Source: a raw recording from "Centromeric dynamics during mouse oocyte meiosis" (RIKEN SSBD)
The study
A set of confocal time-lapses of mouse oocytes in meiosis, concerned with SUMO, PIAS ligases (SUMO E3 ligases), Sgo2 and PP2A at centromeres, and with centromeric cohesion.

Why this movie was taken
It is one of several recordings of oocytes expressing mNeonGreen-PIAS1-CENP-C; others express mNeonGreen-CENP-C without PIAS1, probably as the comparison. CENP-C is a centromere/kinetochore protein, so the fusion was presumably designed to bring PIAS1 to centromeres; the record does not say so. Green is the fusion; magenta is H2B-mCherry (chromosomes). Single fluorescence panel, no transmitted light. Each frame is a maximum projection of 10 planes 2.7 µm apart, so depth is lost and fine detail between planes may be missed. 0.068 µm per pixel, field 30 µm. 45 frames, about 20.1 min apart, 0 to 882.5 min; 19 are missing and black. The stage at the first frame and the strain are not given, and no treatment is stated. Whole-field jumps are probably re-centring of the microscope. Smoothed, gamma 0.8, fixed contrast per channel; bleaching is uncorrected, so brightness changes need care.
Question the movie was meant to answer (inferred): in an oocyte expressing the PIAS1-CENP-C fusion, where is the green signal relative to the chromosomes, and how do the signal and the chromosomes behave over time?

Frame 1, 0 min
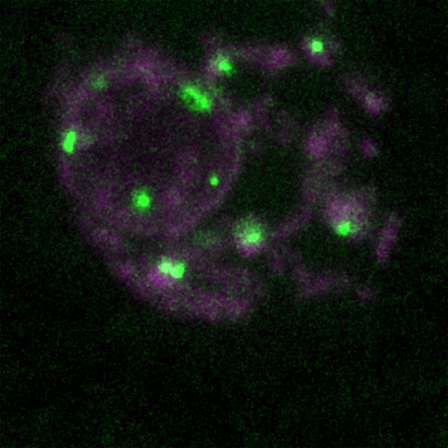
This is a mouse oocyte, and its chromatin is still in an interphase-like state, most consistent with prophase I arrest at the germinal vesicle stage. H2B-mCherry marks diffuse chromatin and strands rather than compact bivalents. Part of this chromatin wraps a rounded, H2B-poor body about 12 µm across, probably the nucleolus. The nuclear envelope is unlabelled, but the PIAS1-CENP-C fusion also fills the nucleus faintly, about twice as bright in its chromatin-poor parts as in the cytoplasm, so the envelope probably still holds a nuclear pool.

A mouse oocyte carries 20 bivalents, hence 40 homologous centromeres, each a pair of sisters. Here the fusion forms only about ten bright foci, some elongated or double, so centromeres are probably clustered, although projection also merges them. Several foci sit on denser H2B patches, as expected for chromocentres, where pericentromeric heterochromatin gathers. Foci that seem to lie inside the nucleolus may be on its surface, above or below. A fainter halo around some foci suggests that some fusion spreads onto neighbouring heterochromatin.

On resuming meiosis, oocytes normally condense their chromosomes, build a spindle and separate homologues, while Sgo2-PP2A protects centromeric cohesin so that sisters stay paired until meiosis II. By presumably tethering a SUMO ligase to centromeres, the experiment asks whether excess local SUMOylation disturbs this. Nothing yet shows an effect: the fusion's localisation does not report SUMO levels or cohesion.

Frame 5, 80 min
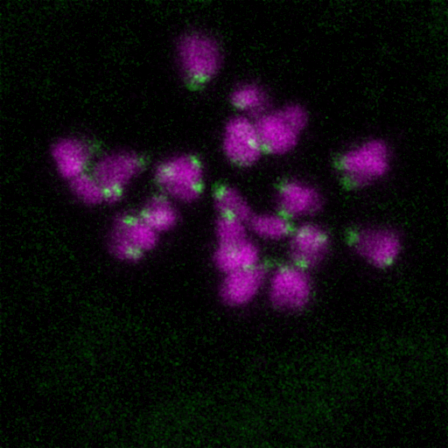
The oocyte has resumed meiosis: its nucleus has broken down and its chromatin has condensed into compact bivalents. Breakdown probably came first, between 0 and 20 min. By 20 min the diffuse nuclear pool of the PIAS1-CENP-C fusion had gone, leaving the chromatin-poor parts of the former nucleus dimmer than the cytoplasm, as expected once the envelope leaks. The large nucleolar body was no longer clearly outlined and H2B formed sharper threads, some still curved along the old nuclear contour. By 80 min there are roughly fifteen separate or touching chromosome masses, probably the 20 bivalents with some overlapping, and neither nucleolus nor nuclear outline remains. This supports the germinal vesicle reading, with Cdk1 activation the presumed trigger.

The centromere clusters have dispersed too. The fusion now marks many small foci at chromosome edges, as expected for individual centromeres. Dispersal probably explains much of their dimming, though bleaching or loss of fusion could contribute. Several outer bivalents carry foci on their inward side, perhaps reflecting early microtubule interactions, but the spindle is unlabelled. The fusion has not visibly prevented condensation; cohesion remains untested.

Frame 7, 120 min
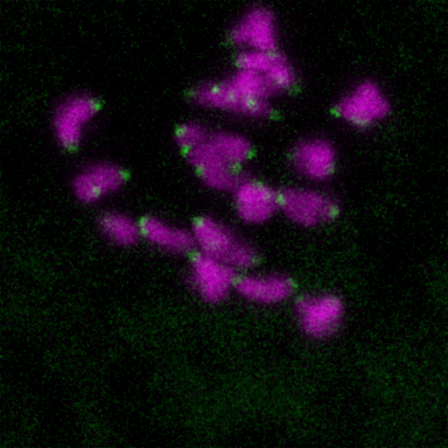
The oocyte appears to be in early prometaphase I, with its bivalents rearranging and some starting to be stretched. Several that looked rounded or irregular at 80 min have elongated or curved counterparts now, though individual bivalents cannot be followed across 40 min. The clearest carry PIAS1-CENP-C foci at opposite ends, and one curved outer bivalent has a focus at each tip. Mouse chromosomes are telocentric, so this fits homologous centromeres being drawn apart while chiasmata and arm cohesion hold the pair together. Microtubules are the likely source of force, but continued condensation or rotation of bivalents could also change their outlines.

Some bivalents now form a loose arc, with several long axes running along it and others pointing elsewhere. No metaphase plate or shared spindle axis has formed. The arc may be part of the belt-like arrangement known from other mouse oocytes, but projection leaves this uncertain. The fusion stays at centromeres, and no homologues have clearly separated.

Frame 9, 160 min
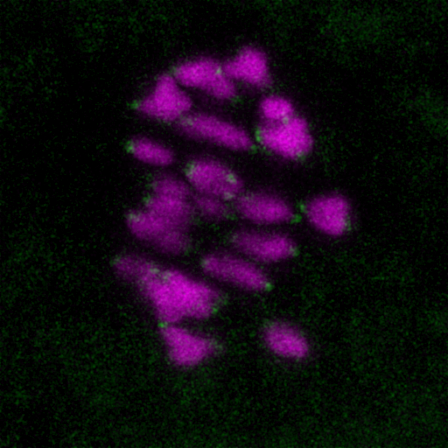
The bivalents are gathering and beginning to share an axis, as expected if the spindle is becoming bipolar in prometaphase I. They now occupy a band about 21 µm long but only about 16 µm wide, compared with roughly 22 µm both ways at 120 min. In the middle of the band, several slender bivalents lie nearly parallel, their long axes running across it. PIAS1-CENP-C foci sit at one or both ends of these, consistent with homologous centromeres being pulled toward opposite poles. The spindle is unlabelled, so its axis is inferred, and attachment stability is untested.

The loose arc seen earlier has not persisted as such, so it was probably a passing arrangement. Congression is incomplete: bivalents remain staggered, with outliers on one side, and some outer ones are rounded, unaligned or viewed end-on. Centromeric foci look fainter, but bleaching, depth or fusion loss could each explain this. Homologues show no clear separation, so arm cohesion appears to be holding.

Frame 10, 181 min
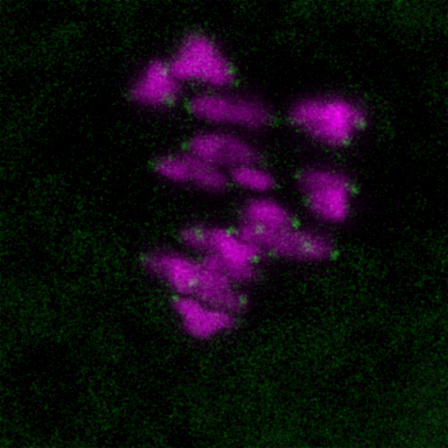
The bivalents are still sorting themselves onto a common axis in prometaphase I, without yet forming a plate. More of those in the middle now lie side by side across the band. One slender bivalent carries PIAS1-CENP-C foci just beyond both tips of its chromatin, as expected if its homologous centromeres are pulled toward opposite poles while chiasmata and arm cohesion resist. This strengthens the case for a shared spindle axis, although the spindle remains unlabelled.

Congression has progressed unevenly. The lone bivalent at one end of the group no longer stands apart; it has probably joined the others, though overlap or a shift out of the imaged depth could hide it. Two masses still lie off to one side, some with foci on opposite edges, so they may be under tension without being centred. The group remains about 20 by 16 µm, barely more compact. In other mouse oocytes, alignment also takes hours, so this is not evidence that the fusion delays it.

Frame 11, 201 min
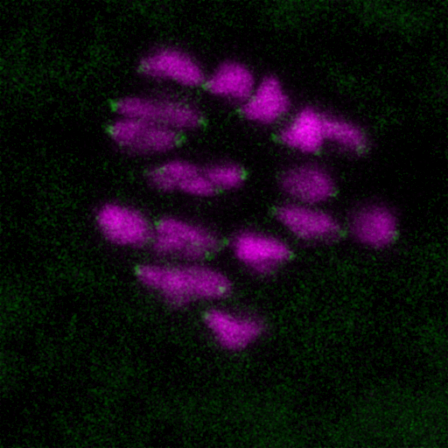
The bivalents have spread apart along the shared axis while keeping their orientation, so congression has loosened in this interval. The group has widened from about 16 to 20 µm along the presumed spindle axis, with its other dimension still near 20 µm, and roughly seventeen masses can now be told apart. This is probably microtubule forces shifting bivalents toward one pole or the other, perhaps as the spindle elongates, although rotation of the whole group could also spread its projection. The narrowing at 160 min was therefore not the start of steady compaction.

Several bivalents look bioriented: two neighbours lying side by side, and another on the far side of the group, carry PIAS1-CENP-C foci at both tips, about 5 to 6 µm apart. That matches the stretched bivalent at 181 min, suggesting that homologues remain linked under similar tension. A rounded outlier with a visible focus on its outer edge may be poorly aligned or end-on. No homologue separation is evident; sister cohesion remains unresolved.

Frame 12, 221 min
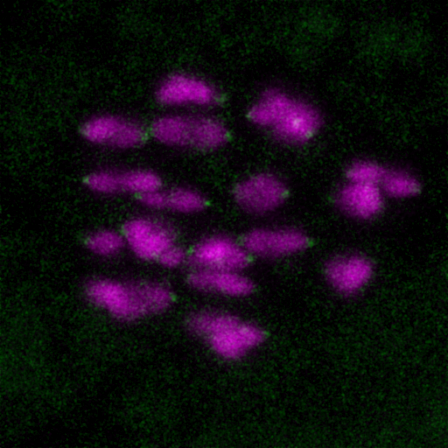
The bivalents are turning more uniformly onto the presumed spindle axis but are still spreading along it, so orientation is running ahead of congression. The group now spans about 23 µm along the axis and 19 µm across it, compared with roughly 20 µm each way at 201 min, and several bivalents lie nearly end to end. Spreading over two intervals, with long axes becoming more parallel, suits an elongating spindle, though rotation in depth could contribute.

One slender bivalent, probably identifiable in both frames, has swung into line with the axis, while its PIAS1-CENP-C foci stay about 4.7 µm apart. Its homologues therefore seem to be under steady pull, with chiasmata and arm cohesion holding. A compact cluster and a rounded bivalent sit well to one side, probably nearer one pole and not balanced between both. No homologues have clearly separated. Whether the fusion contributes to the missing plate cannot be judged without the CENP-C comparison.

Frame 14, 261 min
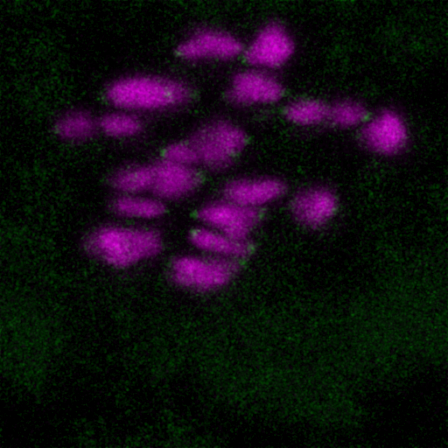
The oocyte remains in prometaphase I. Its bivalents are still changing places but have almost stopped spreading, as though spindle elongation, if that drove the spread, has slowed. The group measures about 24 by 18 µm, against 23 by 19 µm forty minutes earlier. The compact cluster near one presumed pole has loosened; a two-lobed bivalent and a bright rounded mass now lie there, though with one frame missing their identities are uncertain. The other rounded outlier sits only slightly closer to the rest.

Several bivalents still appear bioriented. Two neighbours carry PIAS1-CENP-C foci at both ends, about 4 to 4.6 µm apart, so the pull on their homologues has not visibly grown. The two-lobed bivalent, with foci about 5.6 µm apart, narrows at mid-length, as expected if chiasmata resist tension. On the opposite side, two small masses lie end to end with a faint gap. They could be one strongly stretched bivalent, separate chromosomes or a projection effect, so homologue separation is not established. There is no coordinated anaphase movement.

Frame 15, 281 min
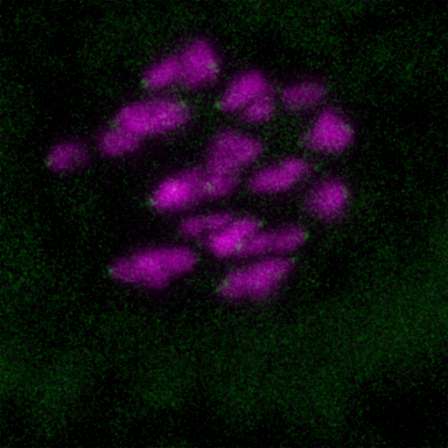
The bivalents have turned together and drawn closer along their shared axis, suggesting that the spindle rotated slightly and that some congression has resumed. The long axes have swung by about 10 to 15 degrees in the same direction while staying roughly parallel. The group has shortened from about 24 to 20 µm along its axis, with its width near 18 µm. Some of this shortening could be tilt in depth, and the group is still no plate.

Two bivalents on one flank carry PIAS1-CENP-C foci at opposite ends, about 5 µm apart, so their homologues still appear linked under tension. The two rounded masses near one presumed pole persist; one has its focus facing outward, and they may be mono-oriented.

At the opposite edge, the gap between the two small end-to-end masses now looks clearer. The outermost has a focus on its outer edge, so separated homologues become more plausible, but a distinct or end-on bivalent remains possible. No coordinated anaphase has begun.

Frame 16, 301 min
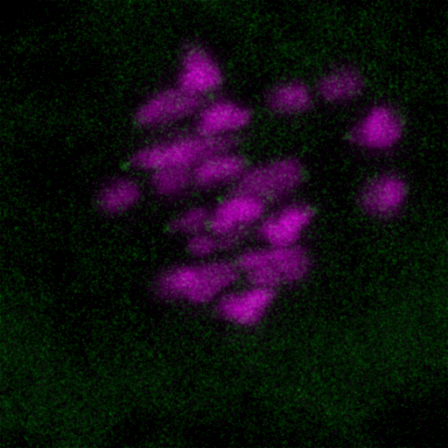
Most bivalents are now congressing into a band, while several are left behind near one presumed pole. The core lies more nearly side by side in a band about 12 µm along the shared axis and 19 µm across it. A gap of about 3 µm has opened between this core and the two rounded masses, which almost touched it at 281 min. Those masses and the outlier opposite remain about 18 µm apart, so the core has tightened and shifted without the whole group shortening. Uneven microtubule attachment could cause this split, although tilt could contribute.

One rounded mass seems to carry faint PIAS1-CENP-C signal on both its inner and outer sides, so being off-centre need not mean it is mono-oriented. Two small, dim masses also stand apart on that side. They could be end-on bivalents or separated homologues.

At the opposite edge, the end-to-end masses remain about 3.6 µm apart, centre to centre, giving no sign of active separation. There is no coordinated anaphase.

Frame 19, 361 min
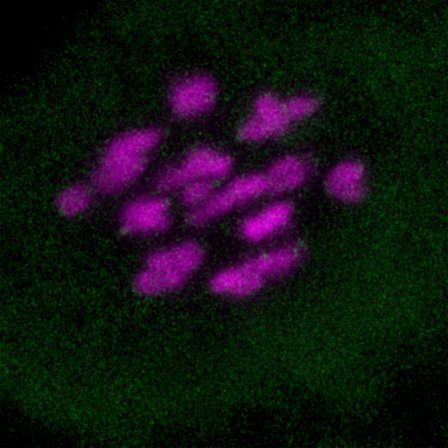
The oocyte remains in prometaphase I: its off-centre bivalents are being drawn back, but the tight band seen at 301 min has not matured into a plate. By 321 min the roughly 3 µm gap beside the two rounded masses had nearly closed. By 361 min only one stands clearly apart there, the other having probably joined a branched cluster. The core has loosened meanwhile, and bivalents are staggered across a group about 20 µm along the axis and 15-16 µm across it. The shared axis has barely turned, by less than about 5 degrees, so the presumed spindle is holding its direction. The limit of the diffuse fusion signal at one corner, probably the oocyte's edge, now lies about 14-15 µm from the group's centre, so the chromosomes may be near the cortex, where meiosis I spindles normally move before anaphase (PMC6168559).

One bivalent carries faint PIAS1-CENP-C foci at opposite ends, about 3.4 µm apart, consistent with biorientation and linked homologues. Opposite, the former outlier touched its neighbours at 321 min, and a small mass again sits at that edge at 361 min. If it is the same one, oscillation or overlap fits better than steady homologue separation. No coordinated anaphase is visible.

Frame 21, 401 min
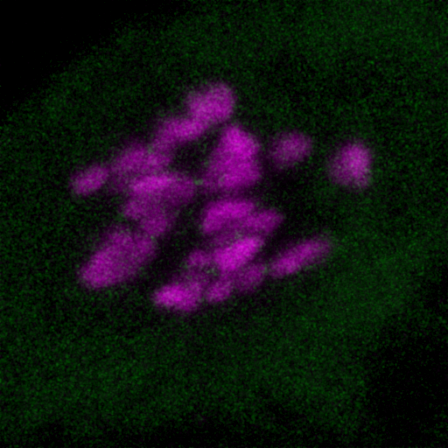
The bivalents are regrouping in prometaphase I, and this looks more like unstable congression than the start of anaphase. Instead of the evenly staggered group at 361 min, the chromosomes now form two overlapping clusters with an H2B-poor lane about 2-3 µm wide between parts of them. This lane runs obliquely to most long axes, and some masses bridge or overlap across the group. The clearest PIAS1-CENP-C focus sits in the gap between the clusters. In anaphase I, centromeres should lead outward, so neither feature suggests homologues parting, although few foci are bright enough to judge.

The whole group spans about 21 µm along the presumed spindle axis and 13 µm across it, changing only modestly. The rounded outlier nearest one pole remains apart, now with a smaller, dimmer mass inward of it, while the small mass opposite touches its neighbours. Uneven kinetochore-microtubule forces could explain this, as could tilt. No bivalent shows a clear focus at both ends, so biorientation cannot be assessed here.

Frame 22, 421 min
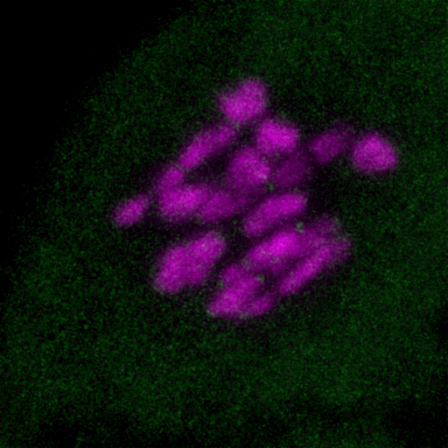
The bivalents are pulling back together in prometaphase I, which supports reading the split at 401 min as unstable congression. A large mass at the trailing edge of one cluster has moved about 2-3 µm inward relative to its neighbours, and the H2B-poor lane has narrowed. Other bivalents that overlapped now appear separate, and several slender ones lie nearly parallel. The group spans about 19 µm along the presumed spindle axis and 14 µm across it, compared with about 21 µm along it before, so it is still no plate.

Outliers persist at both ends, about 17 µm apart. The line joining them has turned by roughly 10 degrees, but the shared long axis of the bivalents has not, so the outliers have shifted relative to the spindle without clear spindle rotation. The dimmer mass has moved closer to the rounded outlier, while the small one opposite has again parted slightly from its neighbours, as oscillation or tilt could produce. The group's centre remains about 13 µm from the oocyte's edge, slightly nearer than at 361 min, which fits a spindle close to the cortex.

A few faint PIAS1-CENP-C foci remain between or beside bivalents, but no clear pairs report biorientation. Homologues are not parting coordinately.

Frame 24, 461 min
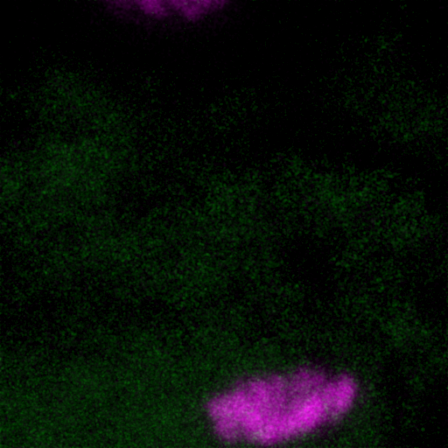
The oocyte has completed, or nearly completed, homologue separation: anaphase I fell between 421 and 461 min. In place of about fifteen scattered bivalents there are now two compact H2B masses more than 25 µm apart, one of them only partly in view. The fully visible set is a packed plate about 10 by 5 µm, lying roughly perpendicular to the line joining the two, as expected for chromosomes gathered at opposite poles. No H2B-labelled chromatin is visible between them, so there is no sign of lagging chromosomes or bridges within the imaged depth.

Separase presumably cleaved arm cohesin after the checkpoint was satisfied or overridden. A plate could have formed in the unseen interval, but anaphase from imperfect alignment is also possible. The separation axis lies about 70 degrees from the earlier bivalent axes, suggesting substantial spindle rotation. The partly visible set may be entering a polar body, though no membrane is labelled. PIAS1-CENP-C foci are unresolved, so sister-centromere cohesion and chromosome number cannot be judged.

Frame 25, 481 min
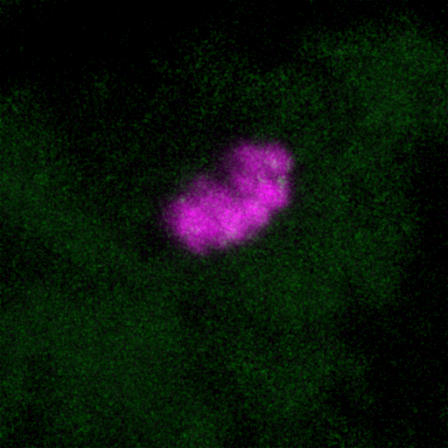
The separated chromosome set remains tightly packed, so the oocyte is probably between late anaphase I and the start of meiosis II, with no sign of decondensation. The one set in view measures about 10 by 5 µm, much as at 461 min, but it has bent into a kidney shape and its long axis has turned by roughly 20 degrees. Residual spindle forces or the formation of a new spindle could do this, as could rotation in depth. It is probably the set fully seen before, now re-centred, although its identity as the oocyte's or polar body's chromosomes is unproven. Its partner would then lie outside the field, so its absence says nothing about the two sets rejoining.

A few weak PIAS1-CENP-C specks appear along one end and at the opposite edge of the chromatin, suggesting that some fusion remains at centromeres after homologue separation. They are too faint and crowded to count or to show whether sister centromeres are still paired. No individual chromatids have clearly come away.

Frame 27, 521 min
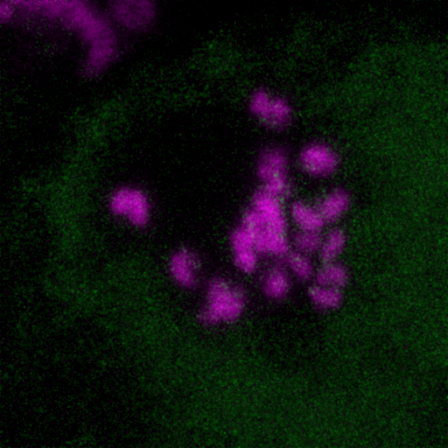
The oocyte has passed from meiosis I into what is probably prometaphase II, with its chromosomes individualising and moving apart without decondensing. The packed set first opened into a ring-like cluster by 501 min, one small mass detaching, then dispersed within the next 20 min. About fifteen distinguishable masses, plus an unresolved central cluster, now span roughly 16 by 16 µm. The chromosomes lie in a zone poor in diffuse fusion signal, perhaps a re-forming spindle region.

Scattering before alignment is expected as a meiosis II spindle assembles, but premature loss of centromeric cohesion would also release single chromatids. Some masses are two-lobed, like paired sisters, and others small and single, but orientation and overlap prevent counting. Faint PIAS1-CENP-C signal on several masses does not resolve sister centromeres, so cohesion remains undecided.

A curved, smooth H2B mass beyond the cytoplasmic signal is probably the partner set in the first polar body. This makes the dispersing set probably the oocyte's own.

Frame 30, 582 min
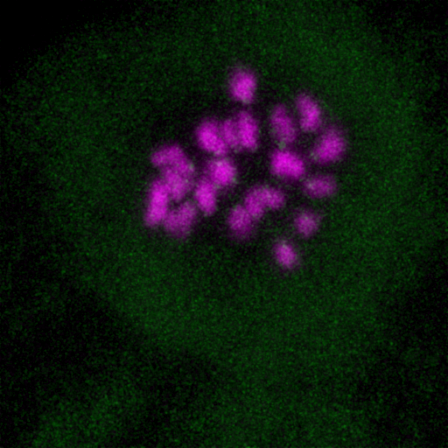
The oocyte's chromosomes have separated into distinct bodies and drawn slightly closer together, still without a meiosis II plate. The central cluster seen at 521 min has broken up, and the outliers lie nearer the rest, so the group spans about 14 by 14 µm instead of 16 by 16 µm. Microtubules of an assembling spindle are probably gathering them, although rotation in depth could contribute. The zone poor in diffuse fusion signal now fits more closely around the chromosomes.

About 18 to 20 H2B masses can be told apart, mostly ovals 2-3 µm long. That is near the 20 sister pairs expected after meiosis I, and well short of the 40 chromatids that complete cohesion loss would release. Overlap and missed planes keep this tentative, and partial sister separation remains possible.

A PIAS1-CENP-C focus lies between two chromosomes and others sit faintly at chromosome edges, but sister centromeres are not resolved. The absent polar body set is probably just outside the field.

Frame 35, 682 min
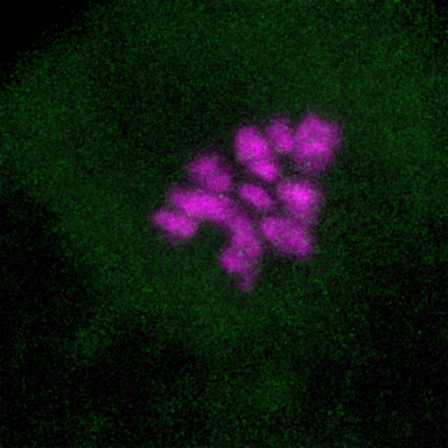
The oocyte's chromosomes are drawing together, as expected if a meiosis II spindle is gathering them, but they have made neither a plate nor a clear common orientation. The group now spans about 14 µm in its longer direction and 10 µm in its shorter one, against roughly 14 by 14 µm at 582 min, and the stray chromosomes have come in. Several of the separable ovals tilt the same way, while others stand at an angle or cannot be resolved, so any bipolar alignment is only hinted at. Paired telocentric chromatids pulled toward opposite poles would eventually line up, but the spindle and centromeres are not resolved, and the unseen 100 minutes may hide reversals.

Only about a dozen masses can be told apart, several of them large or branched. This probably reflects crowding and overlap, not chromosome loss. Nothing suggests a wide scattering of single chromatids, which weakly favours sisters remaining paired. PIAS1-CENP-C gives only faint specks, so local cohesion loss cannot be excluded, and fusion loss, bleaching or depth could explain the weak signal.

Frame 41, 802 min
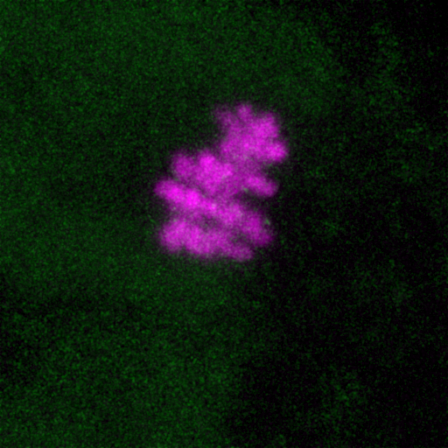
The oocyte is continuing to congress its chromosomes in late prometaphase II, and has come closest yet to a meiosis II plate. The route was uneven: at 742 min a two-lobed mass about 3.5 µm long lay clear of the group. By 762 min nothing stood apart, so it had probably been drawn back, and by 802 min the group had tightened to about 9 by 11 µm. Many chromosomes now lie in parallel oblique rows, as expected on a bipolar spindle.

Several rows are 6-8 µm long, too long for one 2-3 µm chromosome, so they probably contain chromosomes overlapping or staggered end to end. Single chromatids spread along the spindle could look similar, but the outlier's two lobes and its recapture fit a sister pair better. A few weak PIAS1-CENP-C foci persist within and at the edge of the group, too few to test cohesion. No coordinated sister separation is visible, and whether the plate will tighten into metaphase II arrest remains open.

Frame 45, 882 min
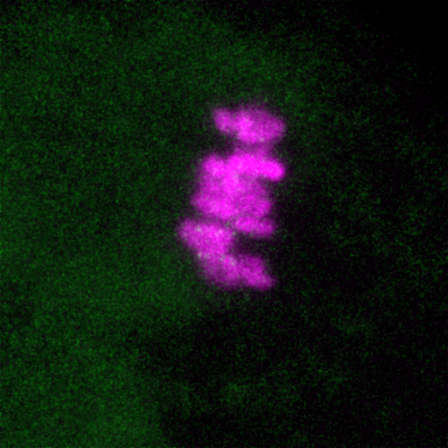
The oocyte has gathered its chromosomes into a rough meiosis II plate, so it is probably entering metaphase II. By 862 min the group had changed from about 9 by 11 µm to a band roughly 7 by 12 µm, and it kept nearly those dimensions to 882 min. Most chromosomes still lie across the band, consistent with sister kinetochores being pulled toward opposite poles. Rows that were 6-8 µm long are now mostly about 5 µm, which supports the earlier reading of staggered chromosomes being drawn to the equator.

Alignment remains imperfect: one cluster is joined to the rest only by faint chromatin or overlap, and the opposite end is bent. Weak PIAS1-CENP-C foci lie mainly within that bent end, but cannot be paired reliably. Plate formation without scattered chromatids favours sisters still being held together, though partial cohesion loss could be hidden. Metaphase II arrest is expected next, but the recording ends too soon to confirm it, and any fusion effect needs the CENP-C comparison.

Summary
This mouse oocyte went from an apparent prophase I arrest to a probable early metaphase II. At 0 min PIAS1-CENP-C marked about ten foci, probably clustered centromeres, on diffuse chromatin, with a fainter pool throughout the nucleus. That pool and the nucleolar outline were gone by 20 min, so the nucleus probably broke down between 0 and 20 min; by 80 min the chromatin had condensed into bivalents and the clusters had dispersed. Microtubules, unlabelled here, presumably then pulled homologous centromeres apart while chiasmata and arm cohesion resisted. Stretched bivalents with foci at both tips, clear at 181-281 min, fit this balance. Congression was unsteady: a band at 301 min loosened by 361 min, and the group split and regrouped at 401-421 min, with the oocyte's edge now about 13 µm from its centre.

Homologues separated between 421 and 461 min, presumably after separase cut arm cohesin. The two compact sets did not visibly decondense; one probably entered the polar body. The oocyte's set dispersed by 521 min, then congressed unevenly into a rough plate by 862-882 min. Metaphase II arrest was not confirmed.

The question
The movie answers this partly. PIAS1-CENP-C sits at centromeric positions: clustered on dense chromatin at 0 min, then at chromosome edges and bivalent tips (80-281 min, clearest at 181 and 201 min). The foci weaken, and from 361 min are too few to follow individual centromeres; specks at 481 and 882 min suggest some fusion remains. Bleaching, depth, dispersal and real loss are not distinguished within this movie.

The chromosomes condense, complete or nearly complete homologue separation (461 min) and form a rough second plate (862-882 min), so the fusion does not block these steps here. Another fusion oocyte of the same date also separated homologues between 421 and 461 min. SUMOylation, Sgo2-PP2A and sister cohesion are not reported, and the few companion recordings, with CENP-C alone or the fusion, are too few and too gappy to show a fusion effect on division.

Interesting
1. Homologues separated within 40 min of a frame without a tight plate (421 min, outliers about 17 µm apart). The checkpoint may have tolerated misalignment, since a few misaligned chromosomes are known to arrest mouse oocytes only weakly (PMC3898714), or a plate formed unseen. The lack of a plate at 421 min is clear; the cause is not. Faster imaging with labelled tubulin, Mad2 staining and CENP-C controls would test this.

2. Centromeric foci faded almost to background by 421 min while diffuse cytoplasmic fusion signal grew. A second fusion oocyte of the same date did the same, but two CENP-C oocytes of that date kept clear foci to about 860 min. If imaging was alike, bleaching alone is an unlikely explanation; weaker retention of the fusion, or its continued translation while bound molecules bleach, would fit. Confidence is good for fading, moderate for a difference from CENP-C and low for redistribution, because expression and display scaling differ and the field moved within the oocyte. FRAP, reduced-exposure controls and endogenous CENP-C staining would help.

3. The compact set scattered across about 16 µm by 521 min and needed over five hours to form a rough plate. Normal spindle assembly or weakened sister cohesion could contribute; a CENP-C oocyte's set also opened to about 14 by 12 µm after its first division, so some spreading occurs without PIAS1. Dispersal is certain, but cohesion loss is only a possibility; about 18-20 masses at 582 min argue against complete loss. Chromosome spreads with centromere and Rec8 staining would test it.

